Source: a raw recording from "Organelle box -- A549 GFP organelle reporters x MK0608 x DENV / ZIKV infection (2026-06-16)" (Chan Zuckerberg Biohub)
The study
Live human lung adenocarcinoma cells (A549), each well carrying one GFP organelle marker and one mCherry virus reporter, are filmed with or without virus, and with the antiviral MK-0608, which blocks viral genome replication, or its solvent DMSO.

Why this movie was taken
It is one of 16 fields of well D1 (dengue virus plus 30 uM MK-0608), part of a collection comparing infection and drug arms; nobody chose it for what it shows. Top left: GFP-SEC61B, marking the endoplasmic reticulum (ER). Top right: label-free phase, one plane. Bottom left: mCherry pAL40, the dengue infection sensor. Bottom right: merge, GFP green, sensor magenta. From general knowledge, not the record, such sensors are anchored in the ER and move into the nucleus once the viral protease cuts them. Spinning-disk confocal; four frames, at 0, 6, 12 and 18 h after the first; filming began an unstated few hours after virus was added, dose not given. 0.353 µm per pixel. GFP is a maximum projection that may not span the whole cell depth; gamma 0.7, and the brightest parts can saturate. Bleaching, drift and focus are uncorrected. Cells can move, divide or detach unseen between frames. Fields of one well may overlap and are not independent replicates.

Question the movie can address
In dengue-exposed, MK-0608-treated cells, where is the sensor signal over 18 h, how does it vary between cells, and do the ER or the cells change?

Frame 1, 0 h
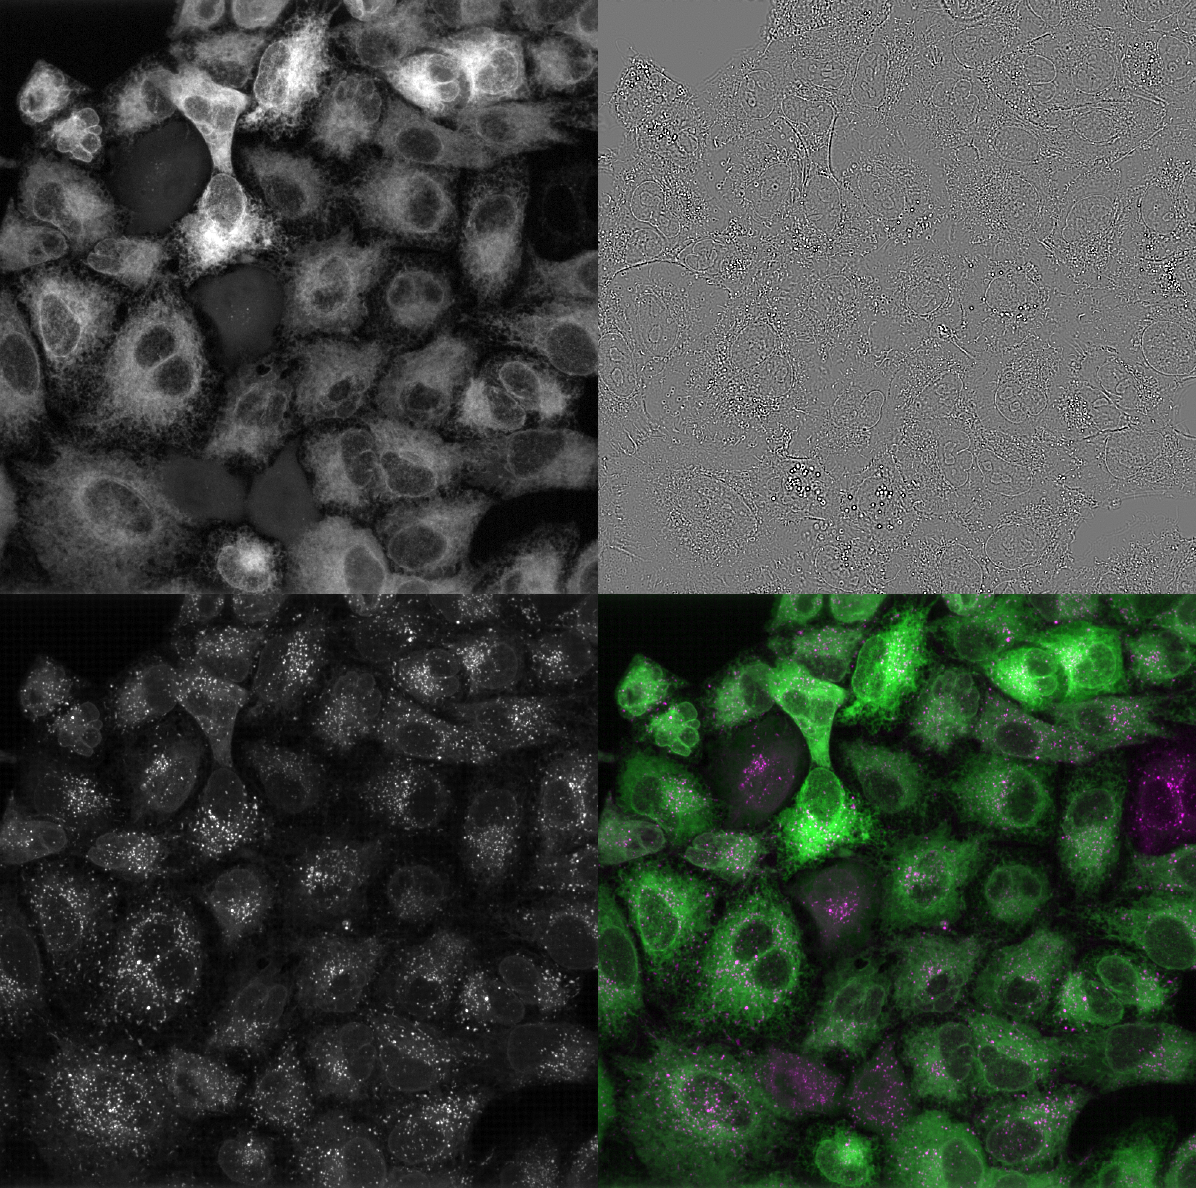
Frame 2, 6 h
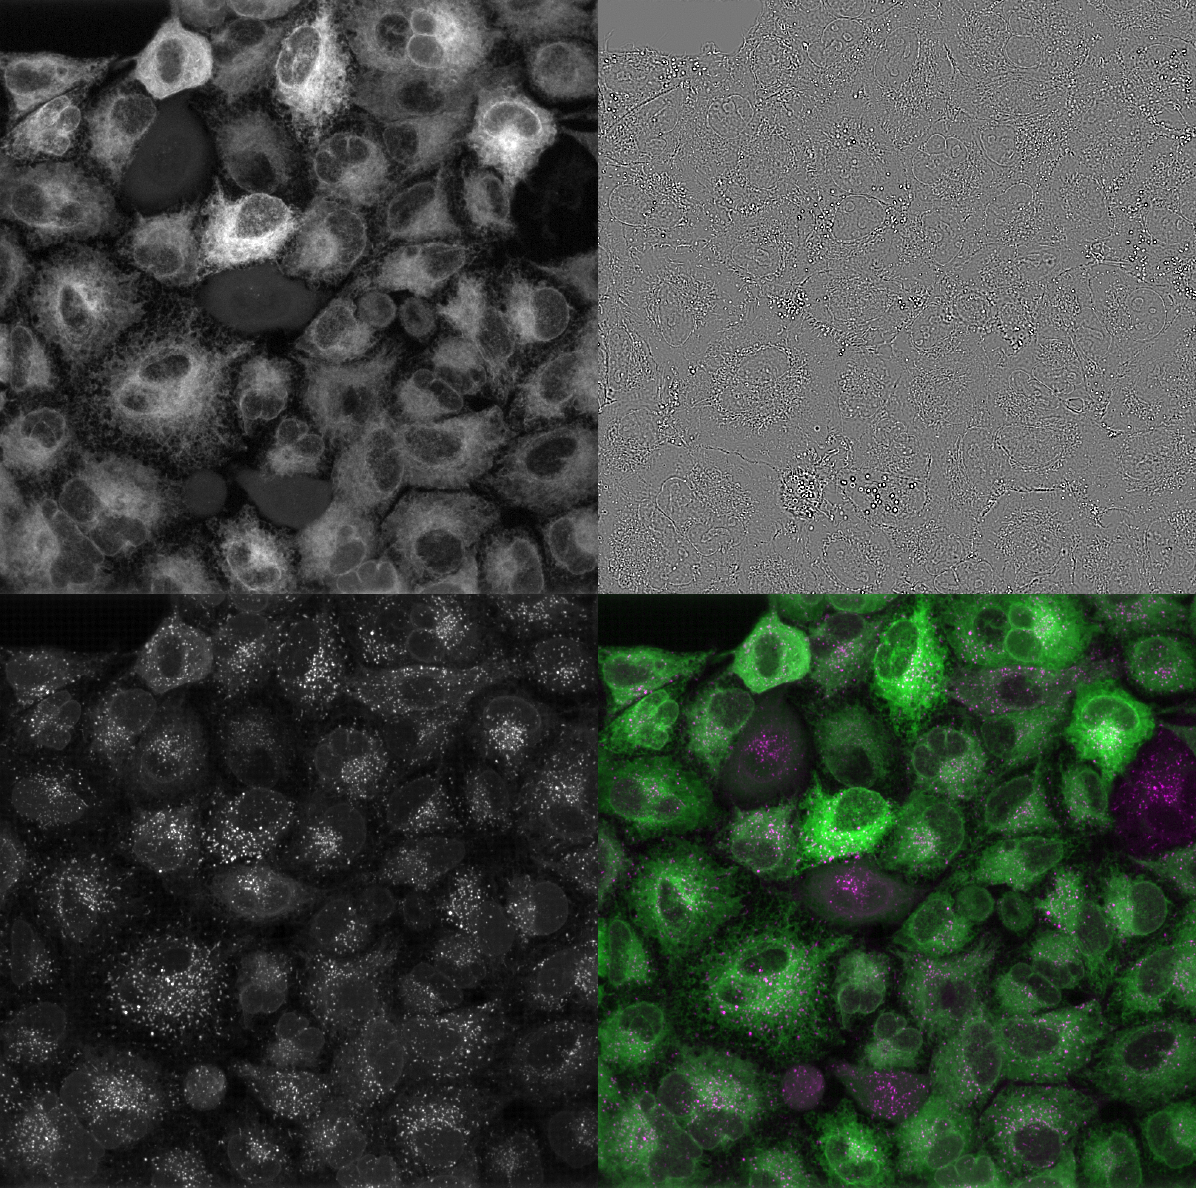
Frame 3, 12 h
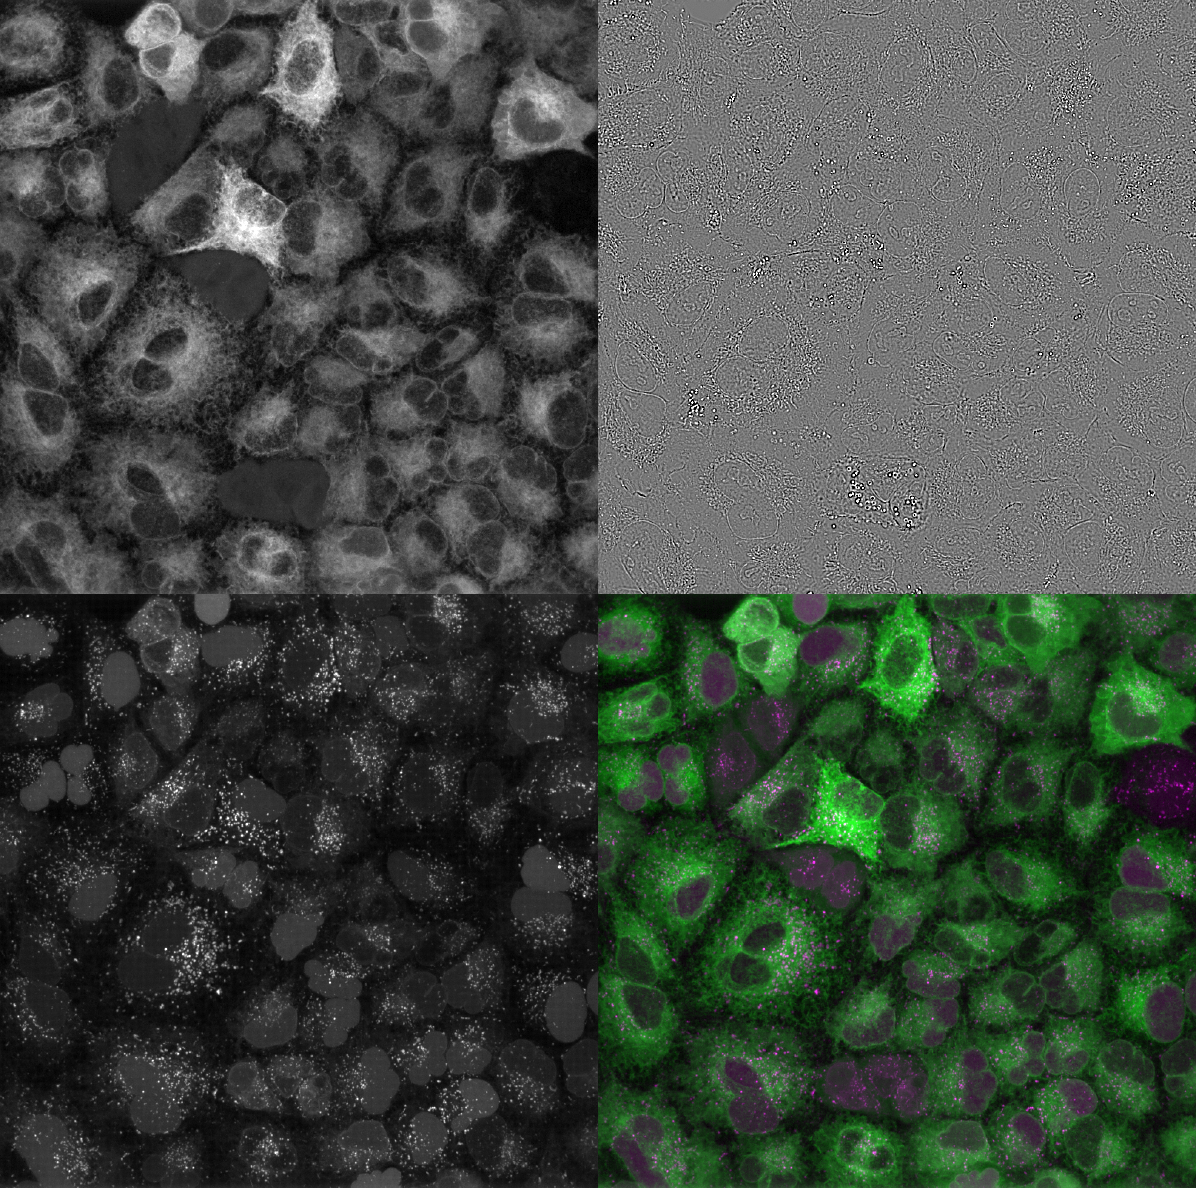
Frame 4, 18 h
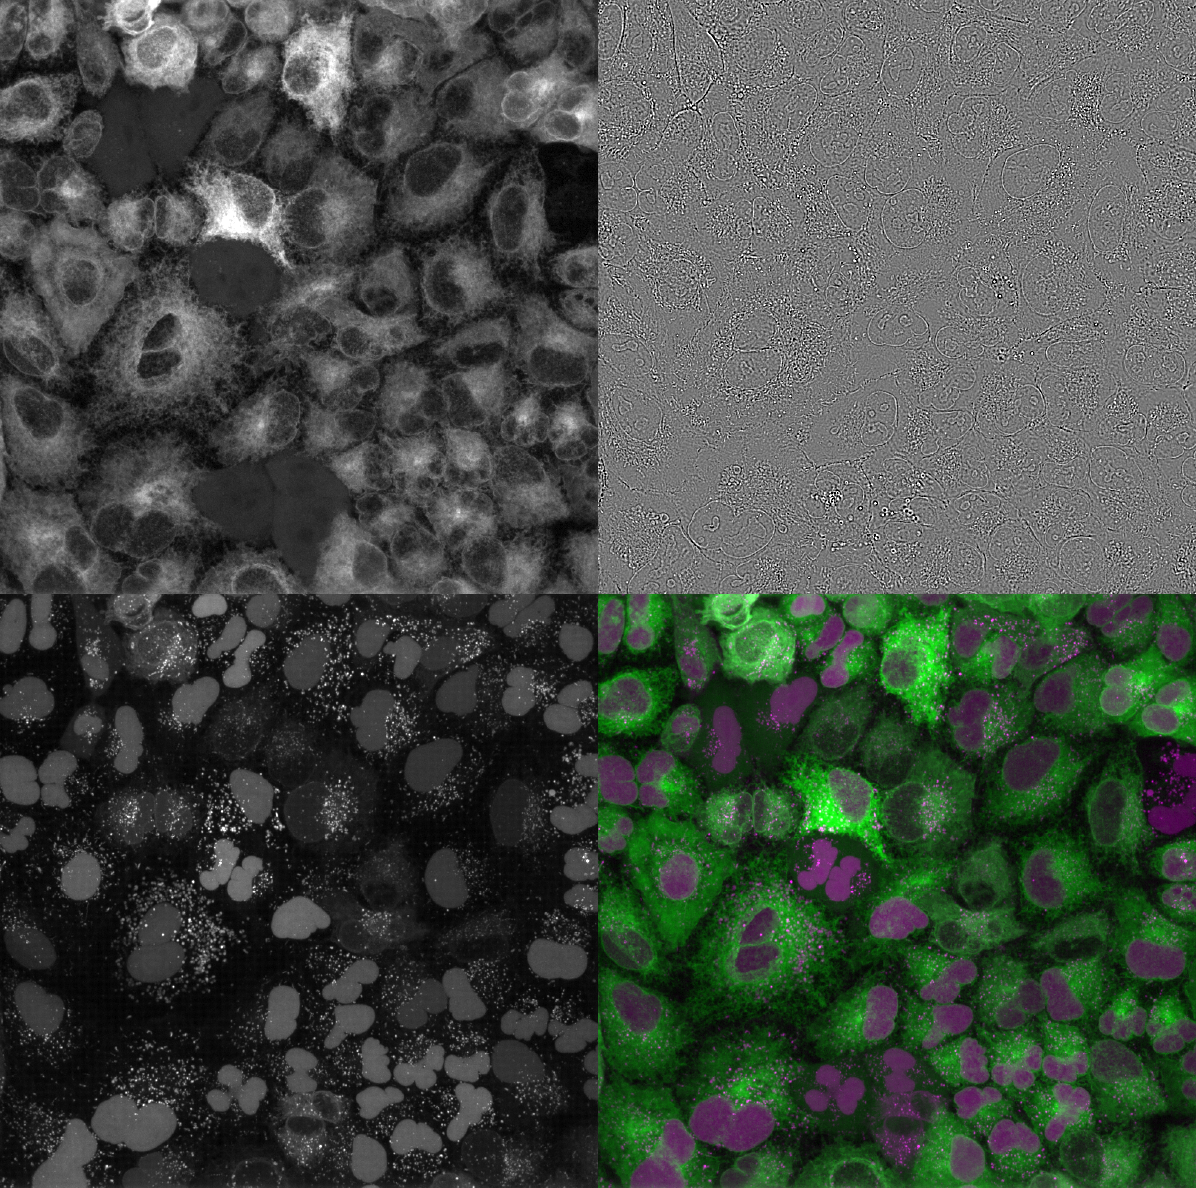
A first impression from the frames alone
Sensor cleavage spreads to most cells under MK-0608 without common compact ER masses. Frames show that most nuclei fill with sensor by 18 h while SEC61B stays mostly lacy, with only modest density in the hollow of a few lobed nuclei. Earlier notes record that compact juxtanuclear ER masses were common in a DMSO dengue field. Inference: protease from incoming genomes or limited copying may be enough to cut the sensor, while large replication compartments need more genome. The reporter and the ER remodelling would then have different thresholds, and sensor positivity alone would underestimate the drug's effect. A simple delay is the main alternative.

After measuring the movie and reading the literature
Antiviral-treated cells trip sensor without large ER clumps
In dengue-exposed cells given a drug against viral genome copying, the infection sensor reached many nuclei by 18 hours while the endoplasmic reticulum rarely formed the bright clumps common without the drug, but a slowed infection could explain most of this.

Dengue's protease cuts a sensor loose to enter the nucleus, while its membrane proteins gather the ER around replication sites. Does a drug against genome copying separate the two? What would decide it is missing: viral RNA and protein per cell, frames beyond 18 h, and replicate wells. The one test possible here, comparing cells in the same sensor state, gives only a modest difference.

The plain pattern is real. In the drug-treated field filled nuclei rise from 0 to 4, 20 and 51 by loose criteria, and 0, 0, 3, 25 by strict ones. In a small sensor-blind sample from three drug fields, 8 of 57 nuclei are clearly positive at 12 h and 32 of 58 at 18 h, so "most cells" is wrong for 12 h and only a modest majority for 18 h. SEC61B masses cover 0.5-1.0% of the area at 18 h in 3 of 3 drug fields, against 0.8% in one uninfected drug field and 7.1-8.2% in 2 of 2 DMSO dengue fields. Contrast is fixed and saturation works against the difference; limited projection depth could hide some masses but hardly this contrast. Each arm is one well.

The interpretation is less firm. At like absolute nuclear sensor, 2 of 90 drug cells but 37 of 107 DMSO cells show strong ER concentration. Yet absolute sensor hardly tracks ER state within an arm: it accumulates and depends on expression. With nuclear level and nuclear-to-cytoplasmic ratio both matched, ER ratio is 1.84 against 2.32, DMSO higher in 24 of 35 pairs, but strong masses are 2 against 5, and 2 against 3 of 28 with tighter matching. In one strict bin the order reverses on few cells (1.85 of 19 against 1.67 of 5). DMSO cells at 6 h are also weakly positive without strong masses (0 of 9), so sensor first, ER later is probably normal. Against pure delay, 16 drug cells already positive about six hours earlier are no further on (1.78), by position match only.

I commit to lower or slower viral output under MK-0608 (about 0.9). Delay alone is the leading form; a lasting dissociation gets 0.3. Protease source, incoming genomes or leak, is untested.

The record reports no result. Nearest is FlavER, where sensor and perinuclear ER rise together in dengue infection. ER gathering in ZIKV infection and organelles formed from viral protein without copying are known, and EC50s of 5-15 uM leave room for residual copying. What is left as new is the two readouts under a polymerase inhibitor, in one well of one experiment.

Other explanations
1) Simple delay along one shared course (about 0.6; a form of the best explanation). For: drug N/C at 18 h is mostly below DMSO at 12 h; sensor precedes strong masses in DMSO (0 of 9 at 6 h); few strong-mass differences in matched pairs. Against: median ER ratio still lower in drug in 24 of 35 pairs; 16 cells positive for about 6 h are no more advanced. Not decidable without later frames. 
2) Sensor is an integral, so like nuclear level means lower current protease in slow cells (about 0.5, compatible with 1). For: N hardly tracks ER ratio within either arm. Not testable here. 
3) Drug acts directly on ER or host (about 0.05). Against: uninfected drug cells have ordinary lacy ER; no test at equal viral protein. 
4) Projection, saturation or segmentation artefact makes the large arm difference (about 0.03). Against: sensor-blind detector, fixed contrast, obvious by eye. For the small matched difference it is more possible (about 0.2): segmentation is imperfect and ER collapse itself lowers the cytoplasmic reference. 
5) Well or density difference rather than drug (about 0.1): one well per arm; sparse D1_8 behaves like dense D1_2. 
6) Sensor entry from crowding or lobed nuclei without virus (about 0.02). Against: B1_4 has lobed nuclei and 0 filled by strict criteria.

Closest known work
Nearest: PMC9640912 (opened in passages; FlavER). Same: live DENV infection, ER-anchored protease-released nuclear sensor plus ER marker; translocation from about 8 h, nuclear sensor correlated strongly with perinuclear ER signal (Fig. 8 caption suggests this plot). Different: no replication inhibitor in the passages read. Left as new: the same two readouts under a polymerase inhibitor, where sensor rises with little ER gathering. 
PMC10754076 (opened in passages): ZIKV ER clusters merge into perinuclear main replication compartments, reduced by bortezomib and a FASN inhibitor; no protease sensor in passages read. 
PMC6508626 (opened in passages): dengue polyprotein without RNA replication still makes vesicle packets, so copying is not itself required when protein is plentiful; EM, no sensor. 
PMC4862633 (opened in passages): 7DMA (same compound as MK-0608, general knowledge) nearly abolishes ZIKV antigen at 11 uM at 72 h; EC50 5-15 uM quoted for related viruses; no ER or sensor. 
PMC12336820 (opened in passages): ER-anchored protease reporters; no polymerase inhibitor in passages read. 
PMC11271582 (opened for keywords, a check, no useful passage; abstract): JNJ-A07 blocks replication-organelle formation. 
PMC6714791 (not opened; abstract): tick-borne encephalitis compartments without RNA replication.

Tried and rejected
First nuclear segmentation mixed perinuclear cytoplasm with nuclei; dropped. Mass >=150 px per cell has a high background in drug cells (32% of 110), so a higher cut is used, and the background is reported. Small bright ER foci in hollow lobed nuclei at 18 h do not exceed uninfected cells by peak counts. GFP-hole nuclei are a small biased sample, especially in DMSO where masses break it; used only as a rough denominator. Matching between frames is by position only. A guessed paper id was irrelevant. Searches for primary translation under a nucleoside inhibitor gave no direct match.

